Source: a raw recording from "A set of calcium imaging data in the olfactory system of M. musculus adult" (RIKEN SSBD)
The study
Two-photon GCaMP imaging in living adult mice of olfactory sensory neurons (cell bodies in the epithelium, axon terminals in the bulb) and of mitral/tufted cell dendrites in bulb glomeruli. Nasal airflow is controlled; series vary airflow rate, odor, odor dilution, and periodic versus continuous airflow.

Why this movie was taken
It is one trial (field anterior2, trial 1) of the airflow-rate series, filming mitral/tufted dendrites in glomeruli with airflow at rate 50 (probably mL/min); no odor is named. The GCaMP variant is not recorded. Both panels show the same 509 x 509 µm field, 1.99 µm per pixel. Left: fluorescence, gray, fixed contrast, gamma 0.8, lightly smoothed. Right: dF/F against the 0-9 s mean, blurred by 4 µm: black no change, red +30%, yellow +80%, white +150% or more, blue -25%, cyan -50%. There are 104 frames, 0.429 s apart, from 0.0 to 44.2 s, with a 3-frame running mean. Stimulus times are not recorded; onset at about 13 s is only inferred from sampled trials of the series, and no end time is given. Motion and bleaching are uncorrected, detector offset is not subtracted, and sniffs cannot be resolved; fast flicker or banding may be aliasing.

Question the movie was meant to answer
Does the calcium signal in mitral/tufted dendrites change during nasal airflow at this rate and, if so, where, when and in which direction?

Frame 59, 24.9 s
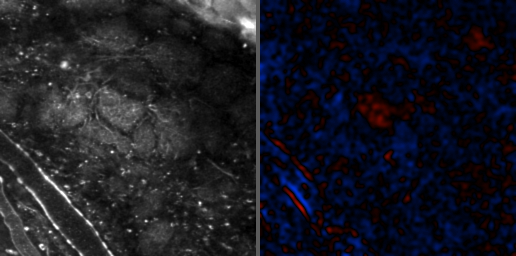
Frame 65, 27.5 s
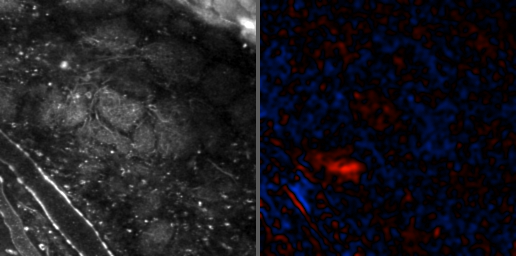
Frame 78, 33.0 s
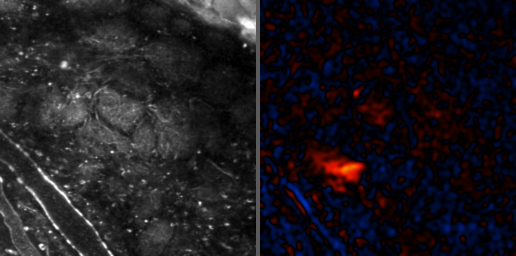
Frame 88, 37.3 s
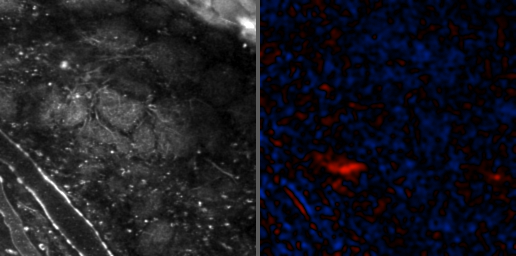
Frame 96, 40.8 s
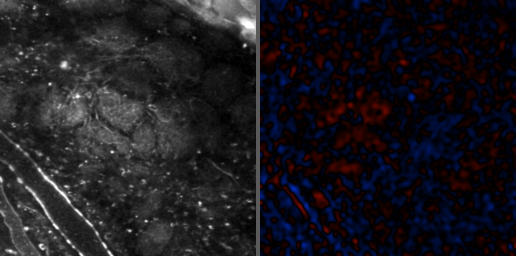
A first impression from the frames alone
One mitral/tufted neuropil patch re-ignites slowly and stays active for about 15 s after the field-wide response has ended. Seen: a fixed, elongated patch rises from about 25.7 s, reaches about 45% in its core at 33.5 s, and empties only around 40-41.6 s. The main response jumped within about one scan and collapsed within about 3 s. The patch builds over seconds, is far above the 6% flicker, and keeps its outline while nearby puncta stay still. Known: GCaMP decay is much shorter than 15 s, so calcium entry must continue. Inference: a self-sustaining tuft depolarisation, repeated bursts, release from local inhibition, or a delayed offset response in one receptor channel. The patch emerges as the adjacent vessel is nearly relaxed, which may be coincidence. The background does not explain it.

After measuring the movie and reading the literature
One patch lights up again and stays lit
In one trial in one living mouse, after a brief response across most of the imaged smell-centre field had faded, one glomerulus-sized patch of output-neuron branches brightened again for about 15 seconds; why it did so, and whether airflow caused it, is untested.

The link to airflow could not be tested: there is one trial, with no valve times, breathing record, control channel or other movie. What follows is one event in one patch.

Mitral and tufted cells, the output neurons of the olfactory bulb, each spread a dendritic tuft in a single glomerulus. In this trial most of the field brightened at about 13 s and faded within about 3 s. One dim patch beside the large vessel then became bright again.

The patch covers about 5,060 um2, the size of a glomerulus. Its core doubled in the main response, dipped about 5% below baseline, rose from about 25 s, peaked at +71% at 33.5 s and was nearly gone by 41.2 s. Because the core was outlined from this response, I redrew it from the first seconds of the rise alone; the later rise still averaged +61%. None of 559 shifted masks, nor of 28 non-overlapping ones, shows a late mean above 10%. Smaller late events exist elsewhere. Drift, focus and clipping do not explain it, and a 3-frame mean cannot create a 15-s event. Fine streaks can be seen brightening in place.

The same pixels decayed with a time constant of about 0.7 s after the main response but about 5 s after the late peak. If this is mitral/tufted calcium, as the record's label implies, calcium entry must have continued. Only two bumps stand out clearly, so separate repeated bursts are not shown.

The vessel was widest at 18.0 s, well before the patch. Neuropil gained more than the adjoining bright punctum at 8 of 10 sites, against a lifted shadow; two sites and a weak correlation with baseline (0.28) went the other way.

The best reading, at about 50%, is prolonged activity in mitral/tufted tufts of one glomerulus. The nearest paper opened shows rat mitral cells firing in prolonged, asynchronous bursts, some set off by odour (PMC4254087). Those last about ten times longer. What remains new is one short example seen as a dendritic calcium patch in a mouse. A delayed or rebound response to airflow is possible (about 20%), but 0 of 66 positions with an equal dip rebounded. Sensory drive to one receptor channel is also open (about 15%), since glutamate input can rise slowly and outlast an odour (PMC8059884). An earlier study saw no spontaneous neuropil transients except with deep breaths (PMC3578271), which weighs against a purely spontaneous event.

The first reader's observation stands; its list of mechanisms cannot be narrowed. The source paper was not found, so whether it plots this is unknown. Repeat and no-airflow trials of this field would decide.

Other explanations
1. Delayed, offset or rebound response of one glomerulus to airflow (about 20%). For: it follows a dip of -5.5% (18.9-23.2 s mean). Against: 66 of 559 shifted masks dip at least as deeply and 0 of 66 rebound; these masks overlap, and a channel-specific rebound remains possible. No valve time.
2. Sensory drive to one receptor channel, such as stray odour or continuing airflow (about 15%). For: glomerulus-sized; glutamate input can rise slowly and outlast odour (PMC8059884). Against: fluctuation correlations with six other spots are weak (-0.18 to 0.13), but drive to one channel need not be shared, so this hardly counts.
3. Neuromodulation or state change (about 5%). Basal forebrain stimulation raises M/T firing for 2-35 s (PMC3778317, abstract only). Against: flat surround.
4. Calcium in another cell type such as astrocytes (about 5%). The slow course fits; the record's label and the shared fast main response do not. Untested.
5. Vessel, shadow, focus or motion (about 5%). The vessel widened most at 18.0 s (+3.3 um) and was +1.3 um at 25.7 s and +0.8 um at 33.5 s. Neuropil gained more than the adjoining bright punctum at 8 of 10 puncta, unlike a lifted shadow. Against this reading: 2 of 10 puncta gained about twice the neuropil, and rise correlates weakly with baseline (0.28).

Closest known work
Nearest: PMC4254087 (opened by passages), rat mitral cells in vivo. Same: prolonged activity bouts, asynchronous between neighbours, sometimes odour-triggered. Differs: single-unit spikes, urethane, about 154 s bursts, no dendritic image, no airflow test. Left as new: one 15-s example seen as a glomerulus-sized dendritic calcium patch in mouse, after a fast shared response.
PMC8059884 (opened by passages): glutamate input to mouse glomeruli with slow rises and slow returns. Differs: odour-evoked and repeatable; the passages read describe no separate second rise about 10 s later.
PMC3578271 (opened by passages): offset responses in juxtaglomerular neurons; no spontaneous glomerular neuropil transients except with deep breaths. This speaks against purely spontaneous neuropil events, though with bulk dye that is not specific to M/T cells.
PMC4684409 (opened by passages): persistent firing over a minute in accessory-bulb mitral cells; different bulb.
PMC3610170 (opened by passages): sniff bursts give apparent offset responses in mouse M/T imaging; interpretation needs sniff records, which are lacking here.
PMC3778317 (abstract only): 2-35 s M/T firing rise after basal forebrain stimulation.

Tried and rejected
- Motion: registration left the trace unchanged. Focus: sharpness constant. Clipping: 0 saturated core pixels.
- Circular outlining: tested with a region from the first 3 s of the rise and with a plain disc; the event remains.
- Chance: 0 of 559 overlapping and 0 of 28 non-overlapping masks.
- Vessel link: out of step.
- Rebound as a general rule: 0 of 66.
- Common drive: first correlation test gave baseline values near 0.9, an edge effect, and was discarded; corrected baseline values are 0.03-0.61 on 26 frames, so the weak late values prove little.
- Travelling spread: half-rise times differ by at most two frames, unresolved with a 3-frame mean.
- Averaging: the 3-frame mean blurs about 1.3 s and lengthens the 0.7-s decay if anything; it cannot make a 15-s event. The colour blur and gamma alter outline and amplitude only. The patch is also visible in gray frames, and all 104 frames were used, so excerpting did not create it.
- First reader: 'about 45% in its core' matches the whole patch (+43%) rather than the core (+71% here); 'empties' is nearly right, with 7-11% left.

